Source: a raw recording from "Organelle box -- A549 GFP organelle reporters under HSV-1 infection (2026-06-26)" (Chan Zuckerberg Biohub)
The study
Live A549 human lung adenocarcinoma cells, each well carrying one GFP-tagged organelle marker, are left uninfected or given mCherry-tagged herpes simplex virus 1 (HSV-1) at MOI 3 (nominally three infectious units per cell), and imaged on a spinning-disk confocal every 3 h.

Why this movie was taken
It is one field of an infected well (B2) in a collection comparing organelle markers with and without virus; for this marker there are 32 infected fields (wells B2, C2) and 9 uninfected ones (well A2). It was not chosen for what it shows. Top left: GFP-tagged H2BC21, a histone H2B marking chromatin, as a maximum projection that may miss part of the cells' depth. Top right: label-free phase reconstructed from brightfield, one plane. Bottom left: the virus's mCherry, which fills infected cells, one plane. Bottom right: Hoechst (DNA), one plane. Seven frames, at 0, 3, 6, 9, 12, 15 and 18 h after virus was added; 0.352 µm per pixel. Contrast is fixed, with gamma 0.7, and the brightest parts can saturate. Bleaching, drift and focus are uncorrected; cells can move, divide or detach unseen between frames.

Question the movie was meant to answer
Do chromatin, cell shape and viral mCherry signal change over 18 h after HSV-1 is added, and if so when and in which cells?

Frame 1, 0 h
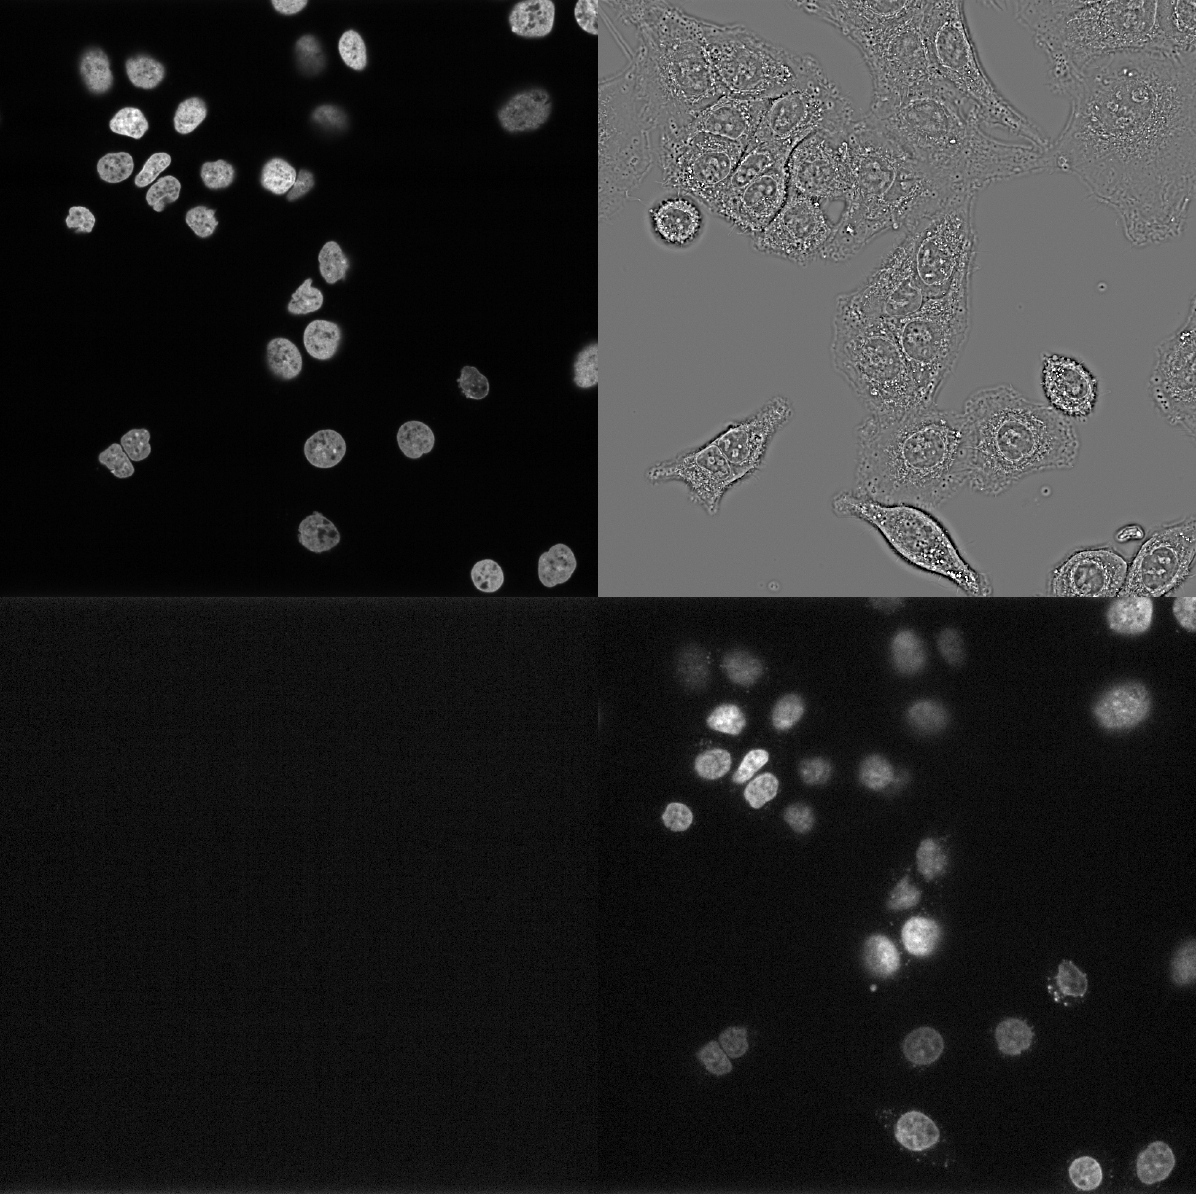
These A549 cells are lung epithelial tumour cells growing as a cohesive island, smaller groups and a few singles, and the virus added to them has to use their nuclei to replicate. From other work, HSV-1 capsids travel along microtubules to nuclear pores and release their DNA inside. Viral genes are then transcribed in waves, and replication compartments expand and push host chromatin toward the nuclear rim. H2BC21-GFP, built into nucleosomes, should report that rearrangement, while mCherry should appear only once a cell expresses the viral genome.

At 0 h no cell shows mCherry above background, as expected before viral genes are expressed; this cannot tell which cells have taken up virus. Chromatin looks like interphase: H2B fills oval nuclei with a fine texture, broken by dark holes that are probably nucleoli, and Hoechst marks the same nuclei. I see no clear mitotic figures. Two nuclei pressed together in the small, angular isolated cell or pair suggest a recent division or a binucleate cell.

Most cells are spread flat with thin margins, and island cells touch along their borders. Two are already compact and rounded, one with a dim, irregular nucleus and Hoechst-positive specks beside it, so it may be stressed or dying. Such rounding predates any viral effect and is the baseline for later changes.

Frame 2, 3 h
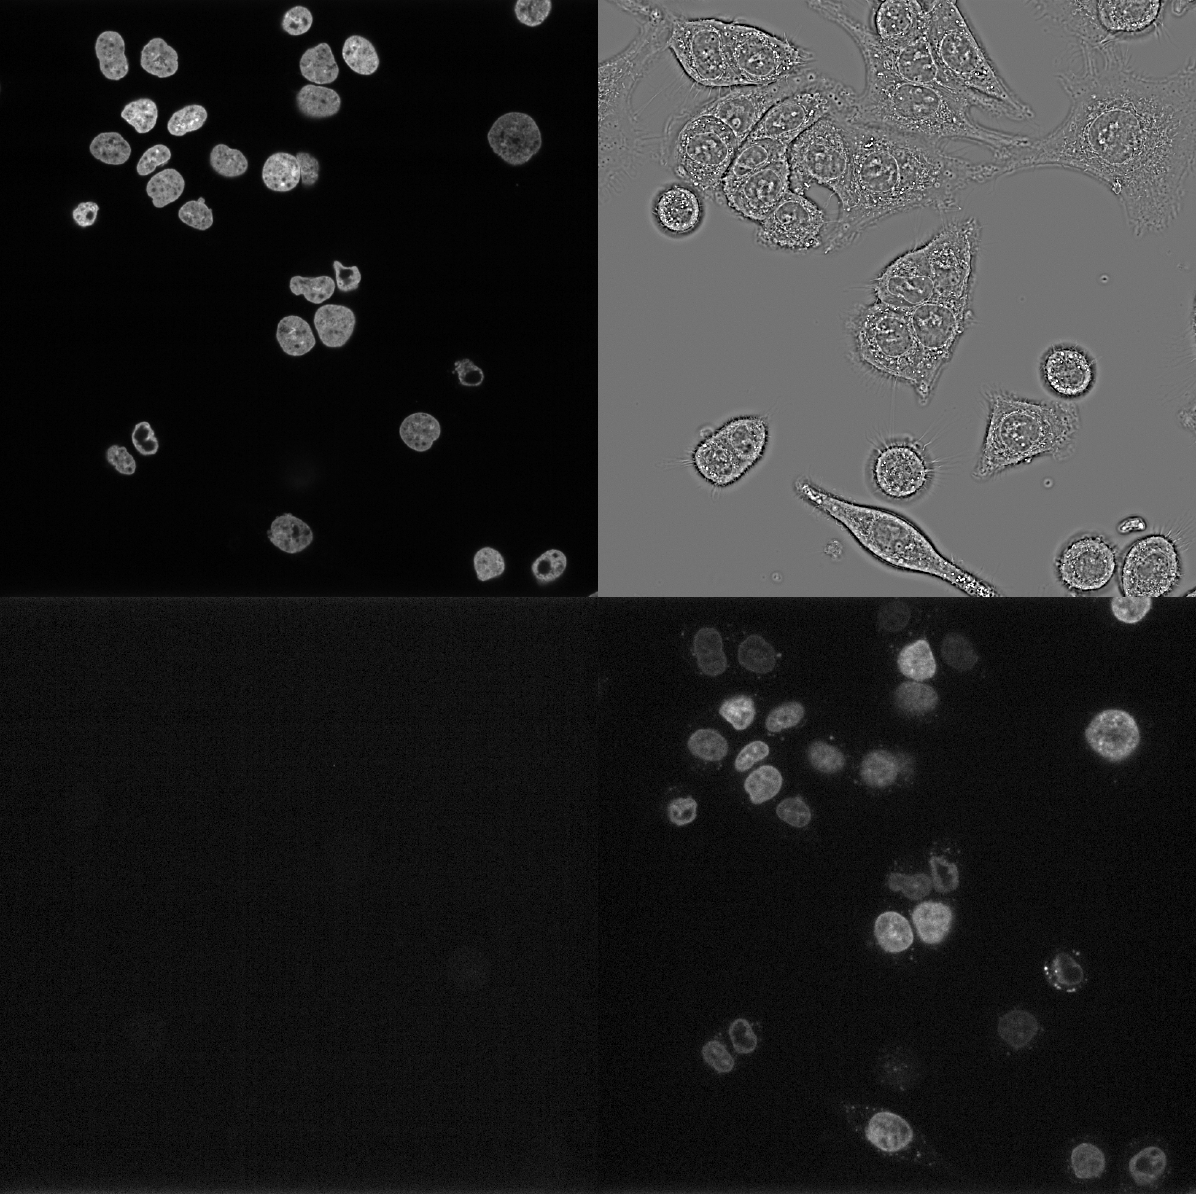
The virus now appears to be remodelling nuclei in a handful of cells, while much of the field loosens its adhesion. Five cells show the first mCherry, a haze barely above background that suggests early viral expression: both cells that were already rounded, one of the isolated pair, one of the small central group and one lower edge cell. H2B in these same cells has opened around dark interiors, from a single enlarged hole in one rounded cell to a near-complete shell in the pair, whose other nucleus keeps its texture and shows no mCherry. Chromatin and expression therefore change together at this resolution. Hoechst shows matching hollows in several, so DNA itself is displaced, probably by early replication compartments, although enlarged nucleoli or dying chromatin could look similar.

The pair, a formerly flat cell and the two lower edge cells have rounded, and the central group has contracted, leaving thin retraction fibres. Cells now cover about 52% of the field instead of 59%, whereas two uninfected fields spread further over the same 3 h, so handling alone is an unlikely cause. Several of the contracting cells have no detectable mCherry. The newly rounded flat cell's chromatin is almost lost, perhaps lifted out of focus, so mitosis cannot be excluded. Island nuclei still look like interphase.

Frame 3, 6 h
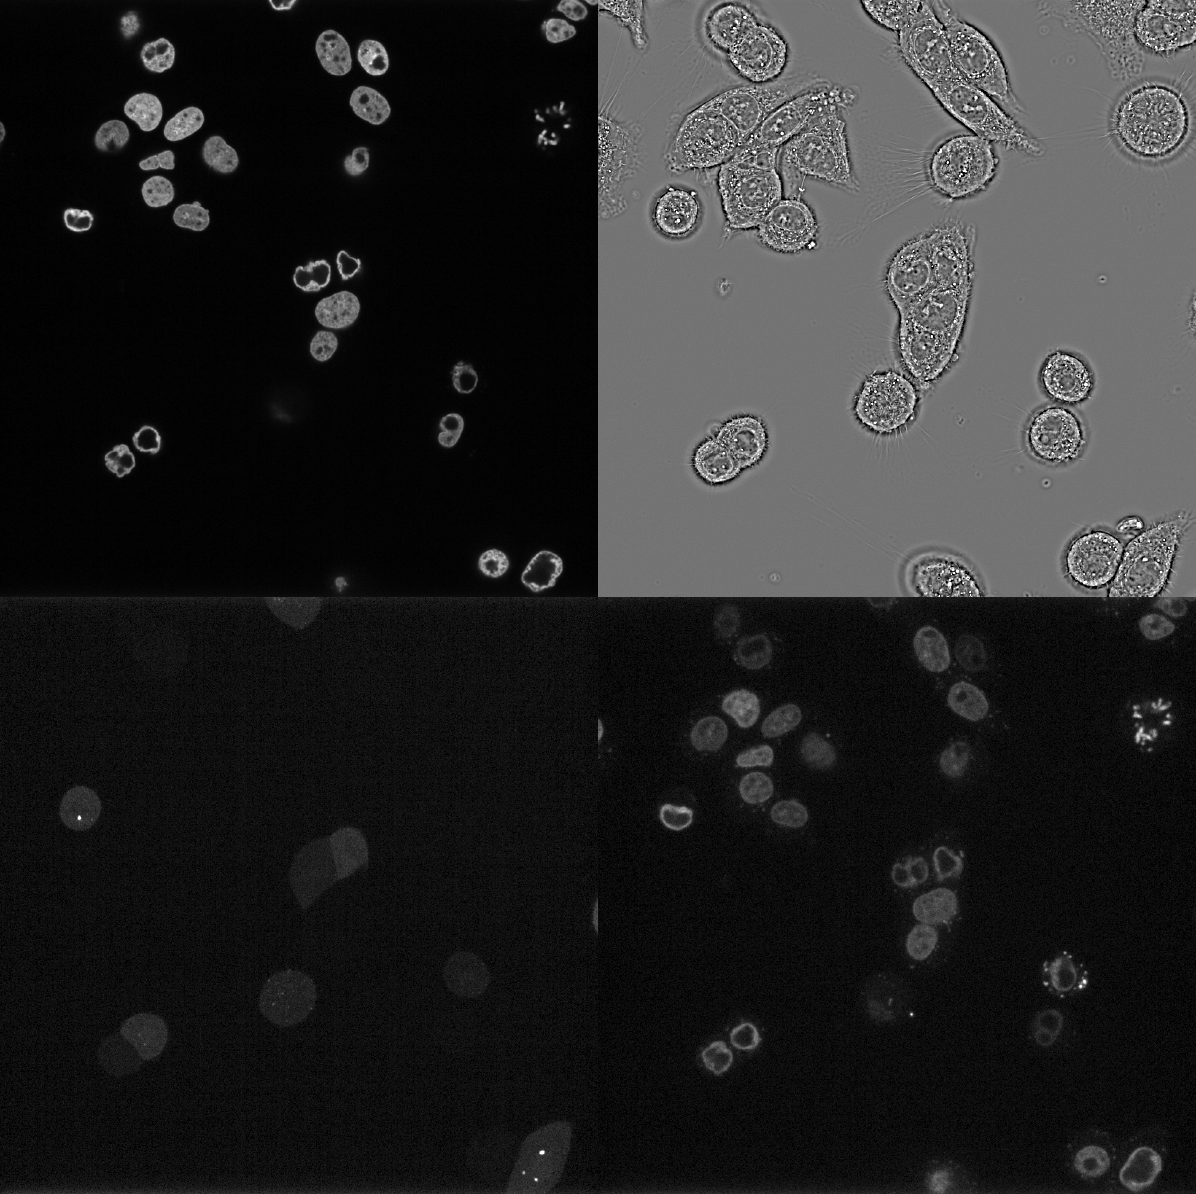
Viral replication is probably now taking over whole nuclei in the early-infected cells. In the central group, the nucleus already hollow at 3 h and its formerly textured neighbour both have a thin H2B rim around an almost empty interior, and both cells express mCherry, while the other two keep interphase texture without it. The isolated pair, a lower edge cell and the compact cell beside the island match this. Hoechst rims show that DNA moves with histone, strengthening the replication-compartment reading over enlarged nucleoli. Chromatin can also change first: the newly rounded cell at lower right has a two-chambered, hollow nucleus while its mCherry is hardly above background.

Rounding follows a looser schedule: the brightest lower edge cell has respread, whereas several cells have rounded with little or no mCherry. The right-hand compact cell stays dim, perhaps too stressed for strong expression. The rounded cell whose chromatin was lost at 3 h is now mCherry-positive and still round, which makes ordinary mitosis less likely.

The large spread cell has rounded too, but its chromatin is condensed into a ring of chromosome-like clumps without mCherry, probably prometaphase. Most island nuclei remain interphase-like.

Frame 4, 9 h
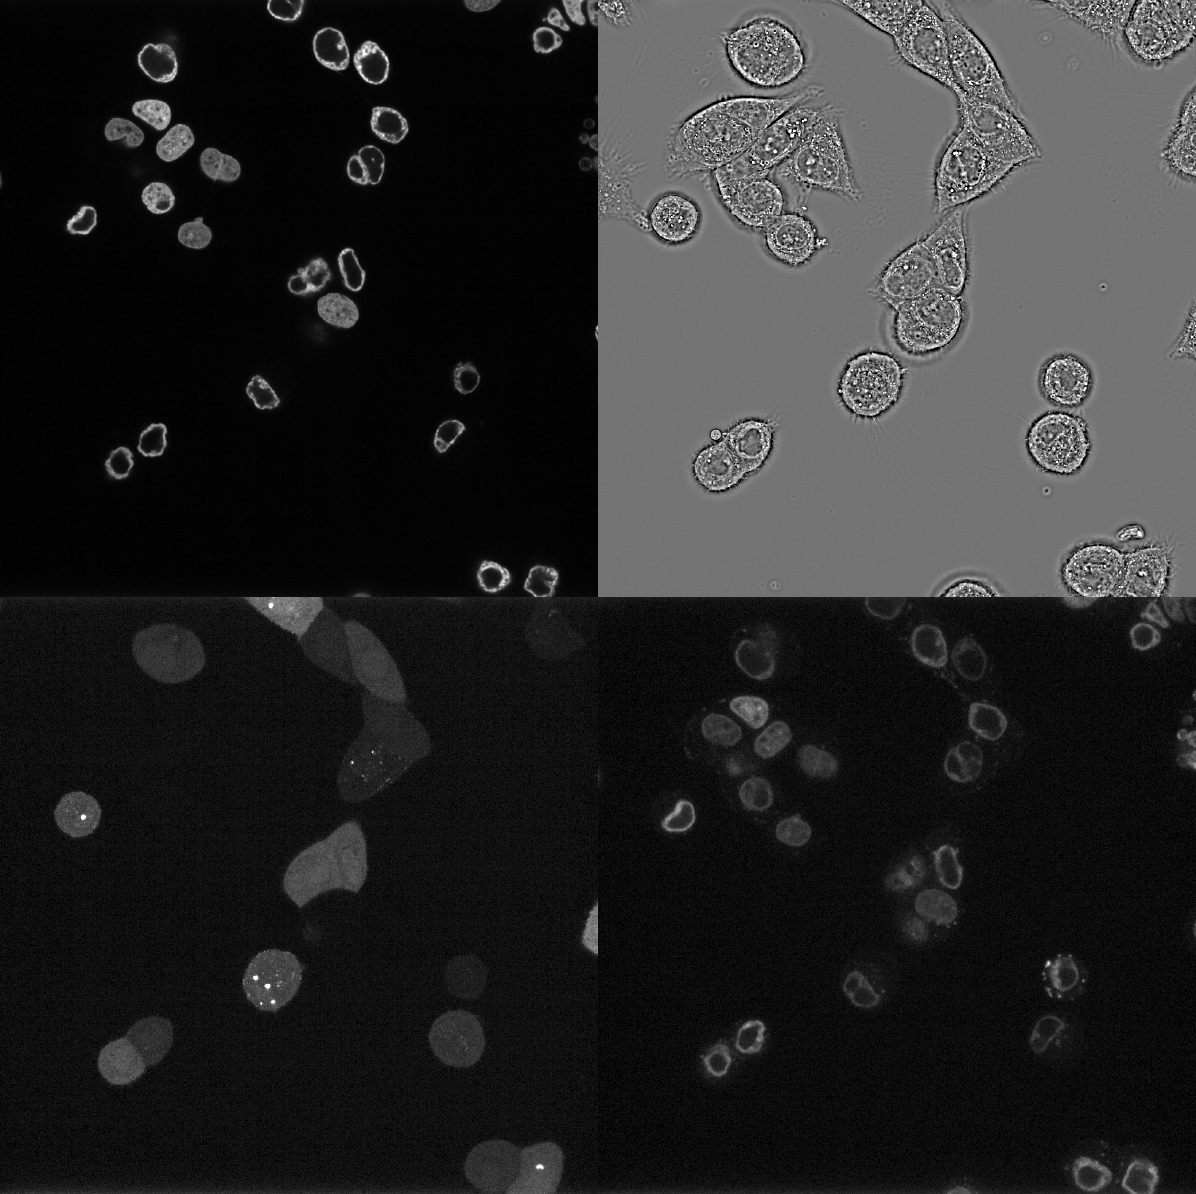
Infection now shows in a second group of cells, the strand above the central group. Within 3 h its mostly textured nuclei have become thin H2B rims with matching Hoechst rims, and mCherry has appeared, so replication compartments probably expand quickly once established. These cells more likely lagged in viral gene expression than caught newly released virus, though spread from the brighter cell at the strand's end is possible. The lower right cell, hollow at 6 h, has now gained clear mCherry. Most already-positive cells brighten as viral protein accumulates, but one of the isolated pair has levelled off and its partner has overtaken it. The adjoining island has no clear mCherry, and its chromatin is still textured except in one nucleus, where an enlarged hole has opened.

The isolated round cell whose chromatin seemed lost at 3 h has a hollow, rimmed nucleus, so its chromatin was probably out of focus. The strand's rounded cell has respread while expressing mCherry, so rounding is reversible and does not track infection stage. In the central group, one of the two textured nuclei has dropped out of focus.

The two touching round cells above the island now look like one large mCherry-positive body, either fused or overlapping. The prometaphase cell, partly out of view, appears to contain small, separate chromatin bodies without clear mCherry, perhaps micronuclei after faulty mitosis.

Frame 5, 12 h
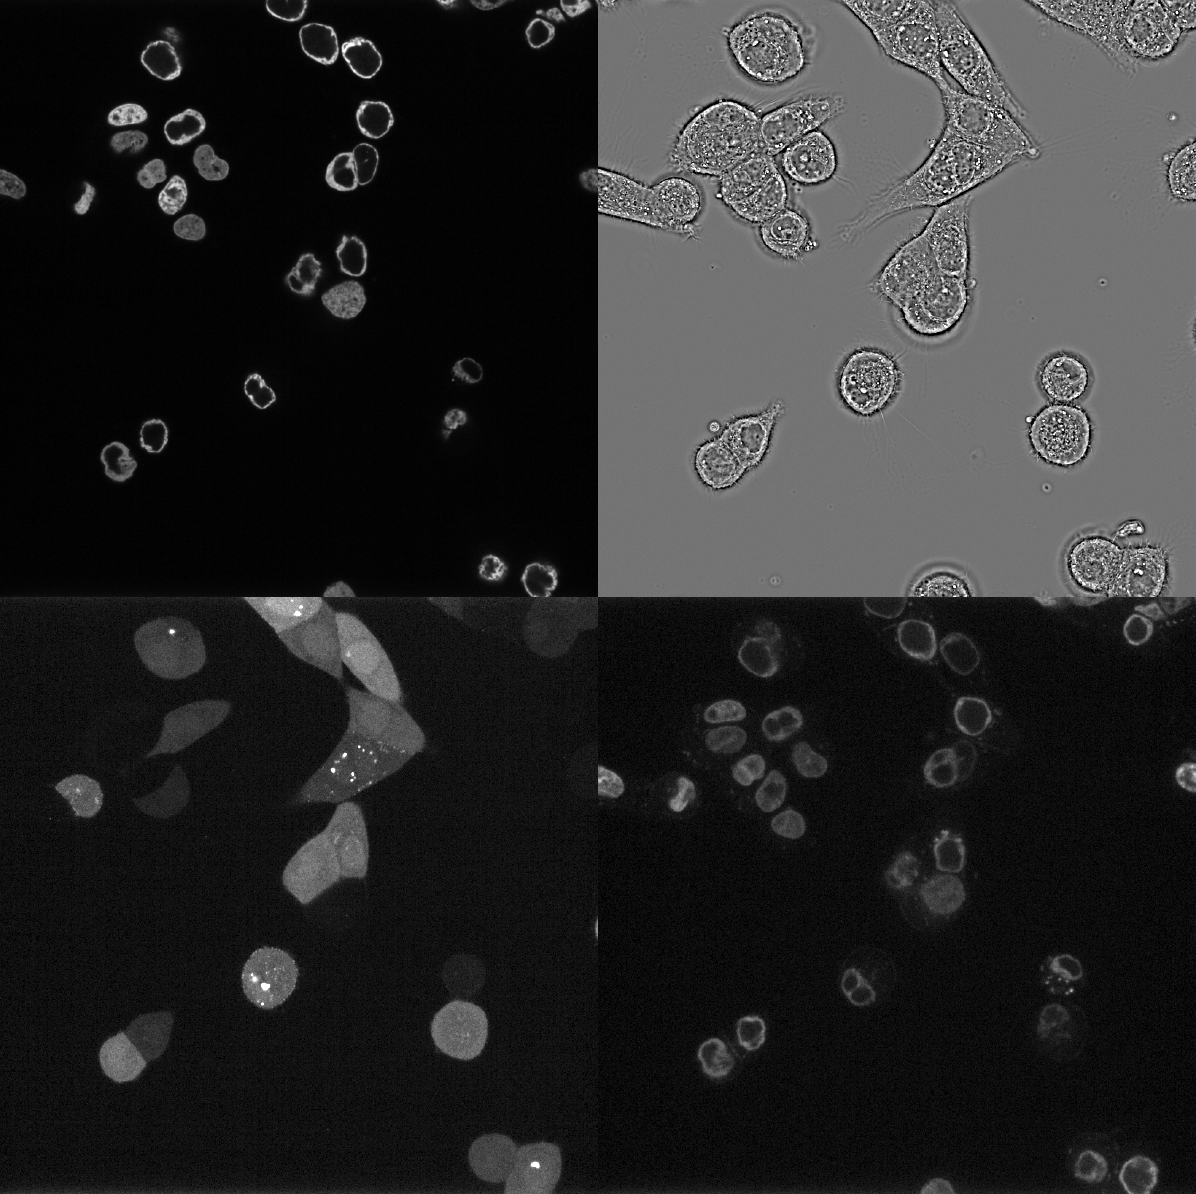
Infection has now reached the island, while most cells infected earlier go on accumulating viral protein. Three island cells newly express mCherry, at different stages: the elongated one has a hollow, H2B-rimmed nucleus with displaced Hoechst; a fainter one's nucleus, which held an enlarged hole at 9 h, is clumped around cavities; and a crescent-shaped cell has only a trace of mCherry and still-textured chromatin. Traces also appear in the rounded remainder of the central group, a spread cell at the upper right border and a round cell at the right edge. The other island nuclei keep interphase texture without clear mCherry, including one in a rounded cell. Slow-starting infections or spread could explain the delay: in fibroblasts, new virus is detectable from 6 h, and later onsets peaking at 8 and 11 h are probably secondary infections (PMC6570482).

The strand's cells brighten strongly and their H2B rims become thinner and smoother. In some, mCherry is stronger over the nucleus than in the cytoplasm, and bright puncta enlarge in the spread cell, perhaps protein aggregates or vesicles.

Two nuclei now look condensed. In the compact cell beside the island, the hollow nucleus has become a dense bar as an mCherry-negative cell presses against it; squeezing or tilting could do this without true collapse. The lower right-hand round cell shows only small H2B clumps while its mCherry triples, but Hoechst still outlines a hollow nucleus there, so focus probably contributes.

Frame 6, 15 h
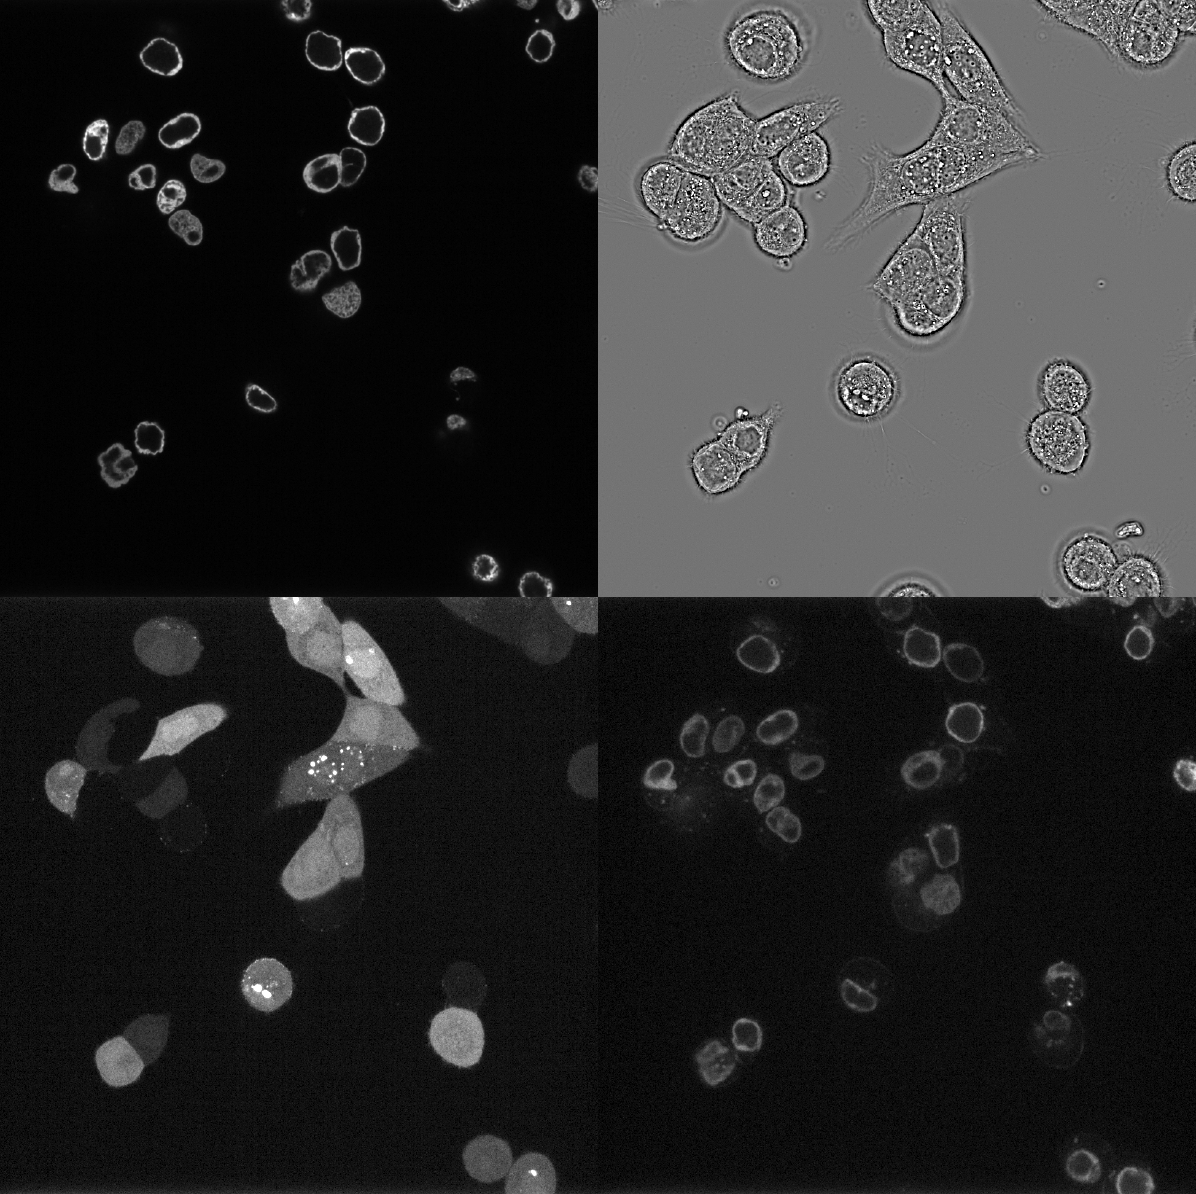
The virus is now moving through most of the island. The elongated cell has brightened about sixfold since 12 h and its H2B rim has smoothed, so expression rises steeply once a nucleus has hollowed. Beside it, the crescent-shaped cell has gone from a trace to clear mCherry, and its nucleus has changed from textured to a clumpy rim, so here expression was detectable before chromatin moved. A small neighbouring nucleus has hollowed as faint mCherry appears in its cell, and cavities are opening in two more. This clustering fits local spread, though slow primary infections could look the same. The spread cell at the upper right border and the round edge cell also brighten. Two rounded cells, in the island and the central group, show a faint haze with peripheral puncta, perhaps attached virus or early expression; the central one has hardly brightened since 12 h.

Cells infected earlier mostly keep their rims, while puncta enlarge in the spread strand cell. The compact cell beside the island again has a partly hollow nucleus, clearest in Hoechst, so its dense bar at 12 h was not a lasting collapse. In the lower right pair, visible H2B shrinks further: the lower cell still brightens, but its upper partner stays as dim as at 6 h, so H2B loss does not track mCherry; focus or stress-related death may contribute. Beside the compact cell, a rounded mCherry-negative cell shows only Hoechst haze and specks, so it is probably dying or out of focus.

